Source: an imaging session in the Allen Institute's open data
# The motor cortex neuron that went quiet just before it was needed

While a mouse sat with nothing to do, one neuron near the surface of its motor cortex fired large bursts about seven times a minute. That neuron was given control of a water port. Its resting activity would have been enough to win about 84% of trials. But the large bursts thinned out in the last minute of rest and all but vanished during the task, and the mouse won 28 of 72.

The surrounding cells were, on the whole, as active as before. This session therefore shows something that averages over successful learners hide: a single cortical cell's calcium activity can fall fivefold within minutes while the network around it looks much the same. It also shows what a brain–computer interface ends up rewarding when its chosen cell falls quiet.

## The circuit and the task

The cells lie 125 micrometres deep in primary motor cortex, at the top of layer 2/3, in a head-fixed, five-month-old male mouse. Excitatory neurons in this layer combine sensory and other long-range input, excite one another, and feed the deeper layers that send commands out of the cortex. Here they make the calcium indicator GCaMP6s, which brightens when a cell fires. A two-photon microscope followed 21 hand-picked neurons about 19 times a second. Activity is given as a percentage above each cell's baseline brightness, and changes in it as percentage points.

One cell, the conditioned neuron, drove the port. A tone opened each trial. Whenever the cell's brightness exceeded a threshold, the port stepped towards the mouth, faster for a brighter cell. Nine steps within ten seconds, about 6 millimetres, made a hit, and a lick then released water. The port followed the cell by about a tenth of a second.

After 3.7 minutes of rest came a first block of 11 trials, with 8 hits. The task was then restarted with stricter settings for a main block of 61 trials, with 20 hits. How much training the mouse had had is unknown. Licks and small shifts of the brain are the only signs of its behaviour, since no pupil, eye or limb measurements were available.

Mice usually learn this task within minutes. In a preprint from the group that developed it, the conditioned neuron's activity roughly doubled over 40 trials while most other cells changed little (Daie and colleagues, 2026). The measurements below come from one session that went differently.

## The conditioned neuron lost its large bursts

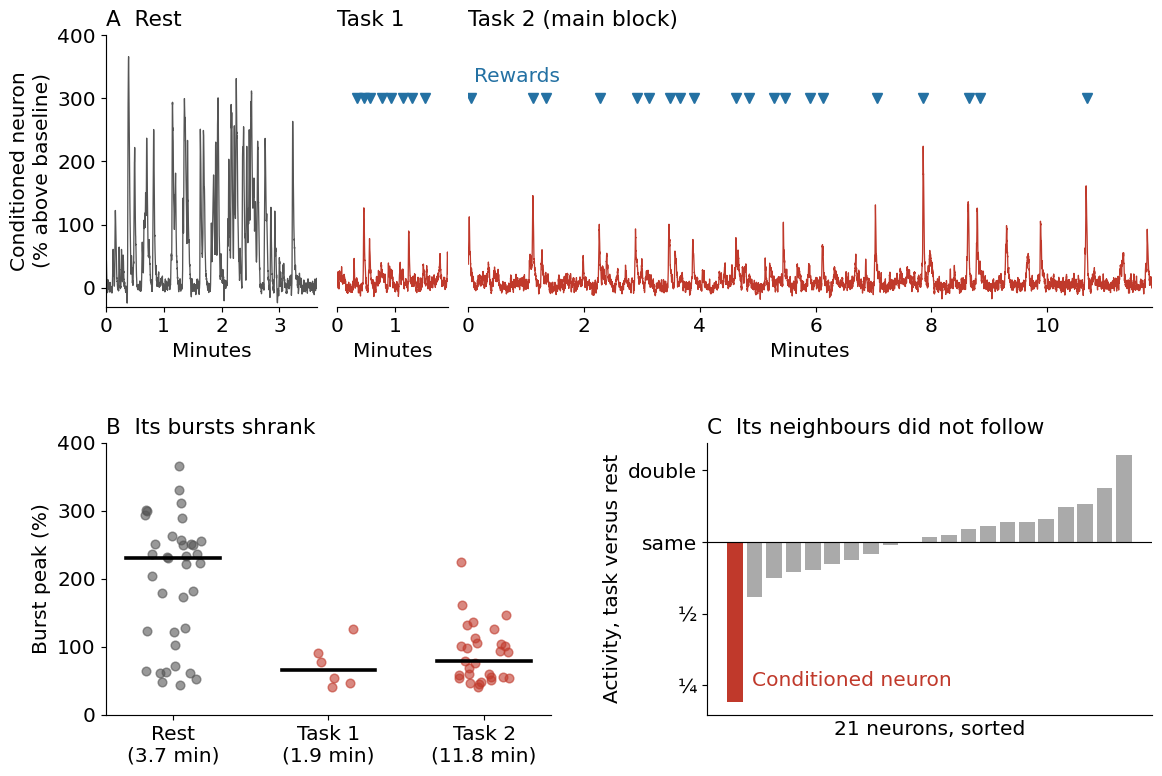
At rest the conditioned neuron produced 25 bursts that rose more than 150% above baseline. In 13.7 minutes of task it produced two. Counting small bursts as well, the rate fell from about 10 a minute to 2.5, and the median peak fell from 230% to 78%. Average activity dropped from 60% to 13%.

No other cell fell nearly as far over the whole task. The median neighbour was 1.06 times as active in the task as at rest, and the most reduced one kept 59% of its activity, against 21% for the conditioned neuron. Background light pulls these ratios towards one in quiet cells, several of which fired large bursts only in the task. The other 20 cells stayed about as correlated with one another as before, averaging 0.15 at rest and 0.14 in the main block.

The cell had not simply dimmed or slipped out of focus. Its baseline brightness was the same at rest and in the early trials. For the first three minutes of the main block the brain typically sat within about 1.5 micrometres of its resting position, and the cell was quiet then too. Eight minutes in, it could still produce one burst of 224%. Nor was it picked on one lucky minute, because 16 of its 25 large bursts came after it had been assigned to the port. Conditioned neurons are chosen for being active, however, so some later decline is expected.

The decline began before any trial. In the last 50 seconds of rest the cell made one large burst and averaged about 20%, against 75% until then. Four other busy cells sank with it, but they recovered during the task and it did not. The loss was complete in the first block, when the mouse was still winning most trials, which is too early for discouragement. A change in posture, movement or alertness is a likelier cause. In whisker motor cortex, for example, about half of layer 2/3 units reduce their firing when whisking starts, and very few increase it (Sreenivasan and colleagues, 2016). The task may have kept the cell quiet, or a spell of bursting may simply have ended.

## The network kept surging, and the cell joined in less

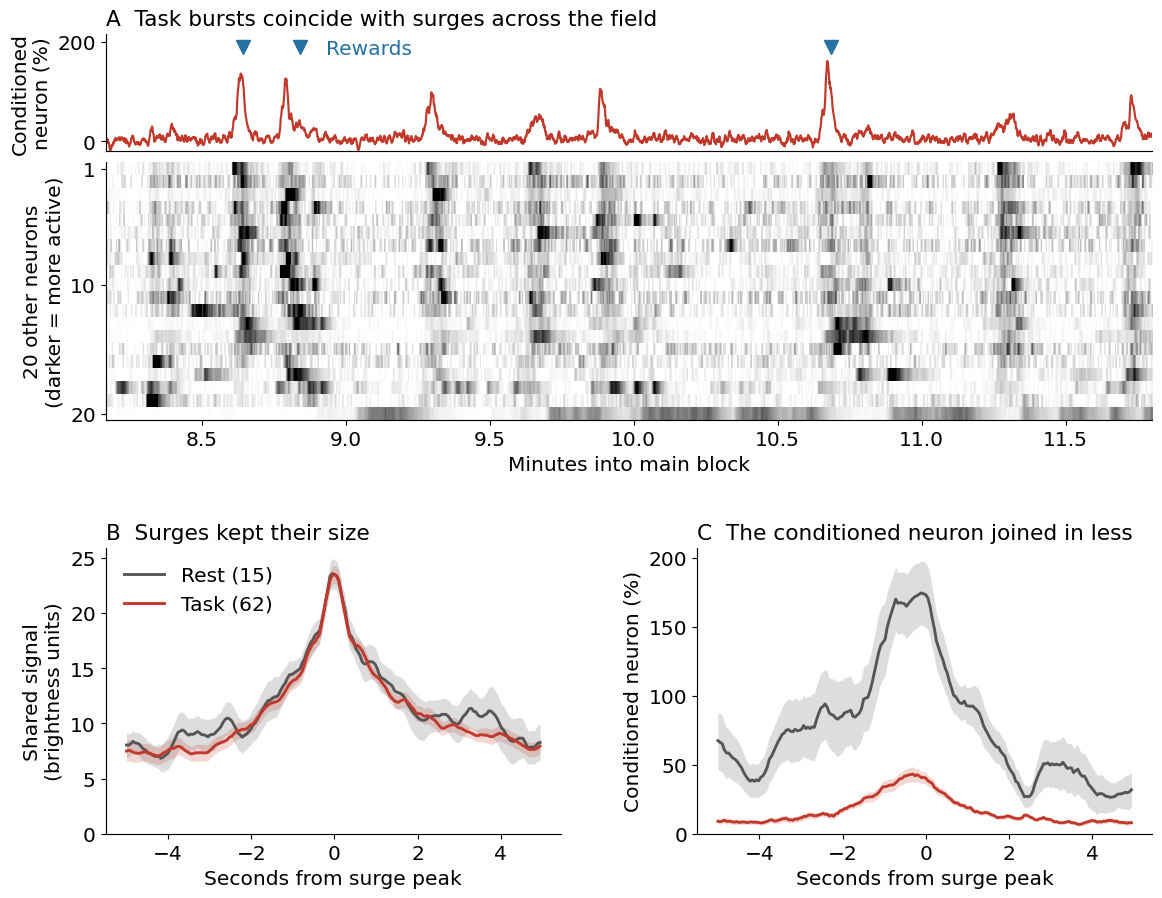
Several times a minute, most of the field brightened together for two to three seconds. These surges appear in the shared signal, meaning the brightening of the typical neighbour at each moment. They came at irregular intervals, 4.1 times a minute at rest and 4.1 times a minute in the main block, with nearly identical size and shape. The short first block had more, 6.8 a minute.

What changed was the conditioned neuron's part in them. At rest, 13 of 15 surges were accompanied by one of its large bursts, where chance would give about half. In the task, 2 of 62 were. Its median peak during a surge fell from 237% to 40%.

The cell also lost most of its activity between surges. At rest, 23 of its 37 bursts fell more than two seconds from any surge. In the task only 6 of 35 did. Rewards accordingly became tied to the whole field: 25 of the 28 came within two seconds of a surge's peak, where chance would give about 30%. In the last second and a half before reward, 14 of the 20 neighbours were brighter than chance.

That count overstates how many cells fired. Each cell's signal includes light from the neuropil, the mesh of axons and dendrites around it. Only five neighbours still stood out before reward once the shared signal was discounted. A surge is probably a broad rise in neuropil activity, together with strong firing in a few cells.

Body movement is the likeliest source. The shared signal rose when the brain shifted sideways in the skull, with a rank correlation of 0.51 in the main block and 0.35 well away from licks, though only about 0.1 at rest. Movement-related activity is known to be widespread in the mouse brain and especially strong in motor regions (Wang and colleagues, 2025). Surges did not need the port or the water: they occurred at rest, and 20 of the 49 in the main block had no lick within three seconds. Nor do they look like simple image displacement, since they brightened nearly every cell and the brain's position explained only 3% of the conditioned neuron's variance.

Two mechanisms could detach one cell from a largely unchanged network. It might receive more inhibition, so that the same drive yields fewer spikes. Or it might depend on a particular input, tied to a movement that the mouse stopped making. At rest it shared activity with two neighbours beyond the common surges, with correlations of 0.47 and 0.42. Both were among the cells that sank with it, which hints at a common input, but both were active again in the main block without it. Either mechanism remains a guess.

## Much of the feedback did not reflect the cell's own bursts

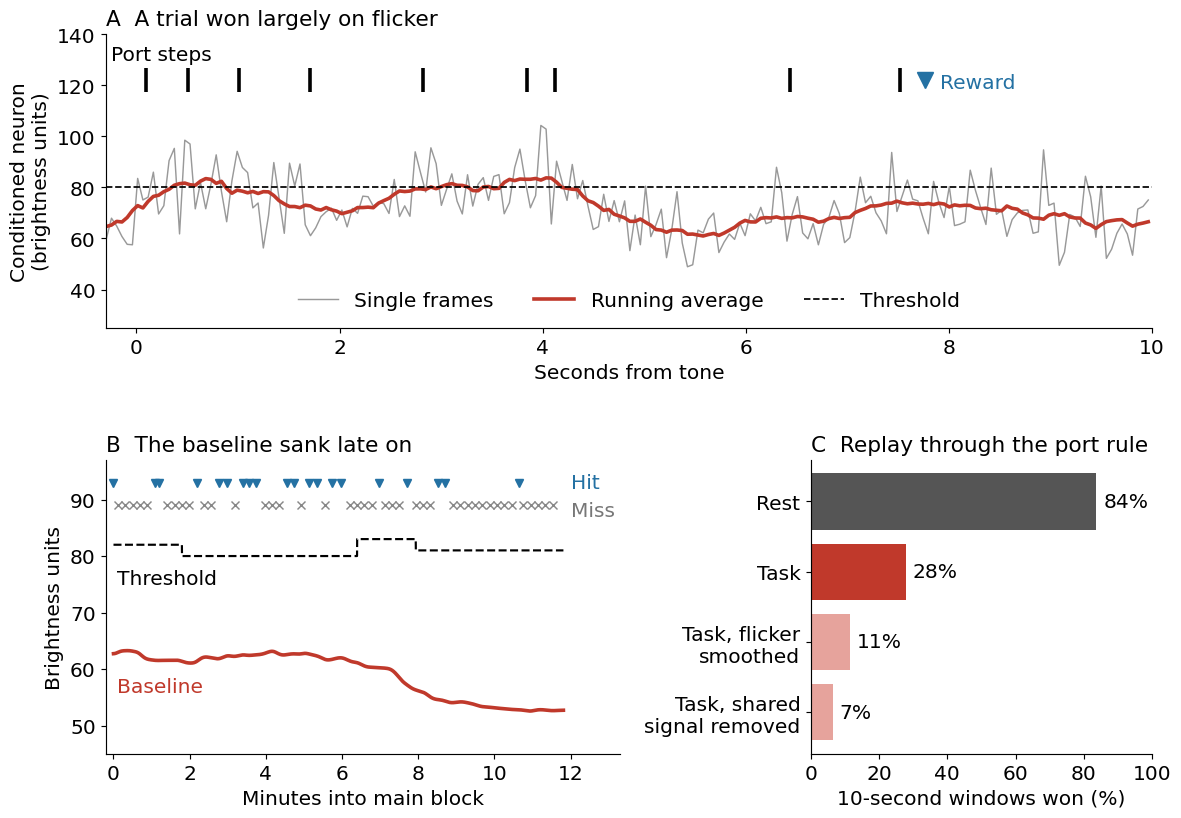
The threshold stood about 30% above the conditioned neuron's baseline. For a cell that regularly reaches 230%, this is a low bar that cleanly separates bursts from silence. For the quieted cell it was a poor one. Frame-to-frame measurement noise was about 15% of baseline, and a surge in the surrounding tissue could supply most of the remaining distance.

In the main block, 165 of 305 port steps, or 54%, came while the cell's average over the surrounding second was below threshold. Brief flickers carried it across. Even on winning trials, a third of the steps were of this kind. The trial pictured is among the more extreme wins, with six of its nine steps taken this way.

Replaying the recorded signal through the port's rule shows how much this mattered. The replay matches the real outcome on 58 of 61 trials and yields 17 hits. With flicker smoothed over a quarter of a second it yields 7. With the shared signal removed it yields 4, though that may also strip out some real firing. The resting signal wins 84% of ten-second windows under the same rule.

The cell did contribute. Its task bursts in the main block were typically 2.6 times the size of the shared signal at the same moment, and they did move the port. But the mouse was being paid for a mixture of this cell, its surroundings and chance. If learning depends on strengthening whatever activity precedes progress and reward, such feedback would do little to single out one neuron.

## The cell did not improve, and a sinking baseline raised the bar

Across thirds of the main block, the mouse won 8 of 20, 8 of 20 and 4 of 21 trials. The conditioned neuron averaged 13%, 11% and 14%, with no trend over trials (rank correlation −0.02). It did respond to the start of a trial, but by only 7 points, far short of threshold. Its activity was also not clearly timed to the trials. Shifted at random against them, it would have won 10 to 18, a range that includes the 17 it wins unshifted.

The poor last third looks like a mouse giving up, but the decline is too small to be sure of (p = 0.15), and the task had also become harder. About eight minutes in, baseline brightness dropped across nearly the whole field. The conditioned neuron's fell by 14%, while the threshold stayed about where it was. The cell now needed to rise more than 50% to move the port. Restoring the old baseline lifts the replayed hits in the last third from 3 to between 6 and 8, level with the 7 in each earlier third. The mouse, meanwhile, still collected its final reward within a tenth of a second.

Why the field dimmed is unresolved. The focal plane moved by about 1.4 micrometres, which suggests an optical cause. Yet bright and dim cells lost similar absolute amounts, which would also fit a fall in background activity as the animal became calmer or less engaged.

## One neighbour fired at trial start and at dry licks

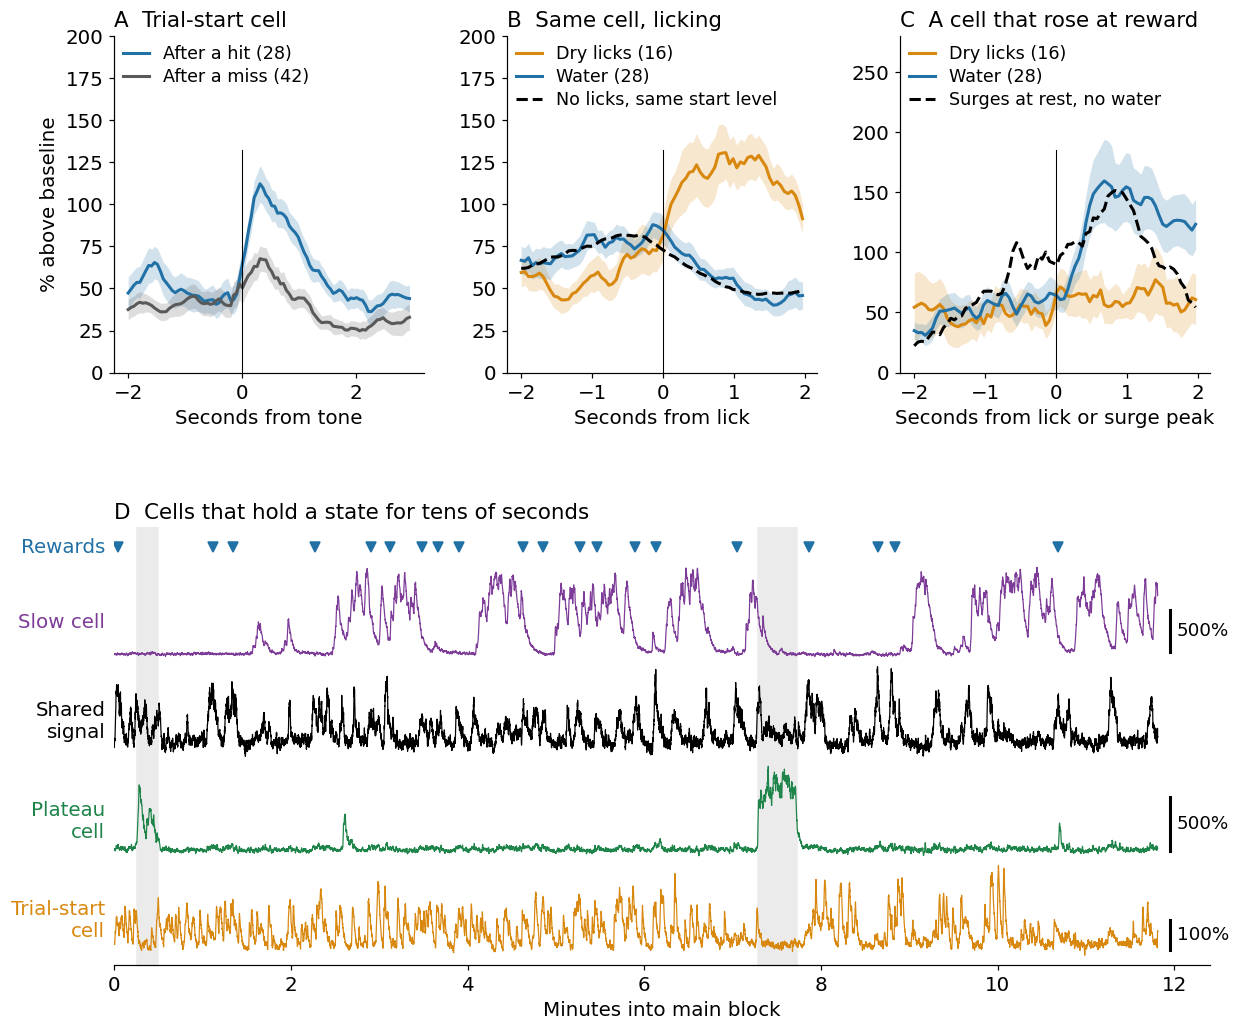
Only one neuron marked the start of trials strongly. It rose by 32 points on average and peaked about 0.3 seconds after the tone. The response was similar in the two halves of the session, at 34 and 29 points. The port withdraws just before the tone, but the cell also responded on the five trials when the port had nowhere to withdraw from, so the sound seems sufficient.

After a hit, this cell responded on 27 of 28 trials and averaged 54 points. After a miss it averaged 16. That difference need not be a memory of success. The port travels farther back after a hit, and the gap shrinks when responses are measured from an earlier reference moment.

The mouse could touch the port from about the sixth or seventh step, before water was available. In 16 bouts of such dry licking, the cell rose by 57 points, and the rise was present in the five during which the port stood still. After the 28 licks that released water, it fell by 25 (p < 0.001 for the difference). That fall is no sign that water suppresses it. From the same starting level, it fell by 27 points at moments with no licking at all.

This cell was thus recruited when water was in prospect but not yet obtained. It could carry an expectation, although it was about four-fifths as active at rest, with nothing to expect. It could equally follow an orienting or reaching movement, since licking a distant port takes a longer stretch of the tongue than drinking from a near one.

## Three cells rose with drinking, but none needed water

As the conditioned neuron and the trial-start cell declined after reward, three other neurons rose, by 40, 77 and 97 points. All three exceeded chance (p < 0.01), and all survived removal of the shared signal. They peaked 0.7 to 0.9 seconds after the water arrived.

The strongest rose just as much with dry licks, so it may follow licking itself. The middle one, shown in the figure, reached half its peak rise 0.4 seconds after water and barely moved with dry licks. It responded clearly on only 13 of 28 rewards, however, and its preference for water falls short of significance (p = 0.09). The weakest did not reliably distinguish the two. All three also joined the surges at rest, when no water was given. The middle and weakest cells then reached about 150%, as high as after reward.

The division of labour was fairly stable. Across all 21 cells, the changes at reward in the first 14 hits predicted those in the last 14, with a correlation of 0.87, or 0.58 by rank. Pyramidal cells in motor cortex are known to respond to novel rewards and to habituate over a week of training (Lee and colleagues, 2022). These three did not weaken within this short session. Input related to the tongue, jaw and swallowing could account for them without any signal of value.

## Two cells held their activity for tens of seconds

The most active cell in the field ran against the surges. This slow cell stayed more than 300% above baseline for 40% of the main block, in episodes lasting, with brief dips, up to 53 seconds. It was negatively correlated with the shared signal both at rest (−0.36) and in the main block (−0.29), beyond chance in each, though not in the brief first block.

It fell during 19 of the 20 task surges that found it active. Over four seconds it dropped to a median of 39% of its earlier level, against 80% at random times. The effect was only borderline for surges without licking, and at rest it fell in just three of seven. In the four seconds after reward it averaged less than half its usual activity.

It may be a cell that fires during stillness and is inhibited when the animal moves or drinks. It was not a useful sign of disengagement, because trials that began with it active were won as often as the rest, 30% against 32%. Its signal also took about three seconds to decay, so slow calcium clearance probably exaggerates how continuous its firing was.

A second, usually silent neuron did something stranger. Seven minutes into the main block it switched on within half a second, held about 530% for 27 seconds, and switched off. For that same stretch the trial-start cell went silent, averaging 2% against its usual 41%, and it ignored three successive tones. The brain stayed in place and the mouse made no contact with the port. During a weaker, 14-second episode early in the block, the trial-start cell also fell below half its usual activity. A held posture that excites one cell and suppresses another would fit, as would local inhibition recruited by the active cell. Two episodes make an observation and no more.

## What this patch of cortex suggests

In this mouse, the upper layer of motor cortex surged collectively a few times a minute, while the participation of single cells could change sharply. Different neighbours followed trial onset, licking and the lulls between surges, and the cell with the most at stake withdrew.

The broader inference, which one session cannot establish, is that a few minutes of a neuron's activity at rest can be a poor guide to what an animal can summon from it during a task. A second rest period would have been the best test. If the large bursts had returned when the trials stopped, that would point to the task as the thing that kept them away.

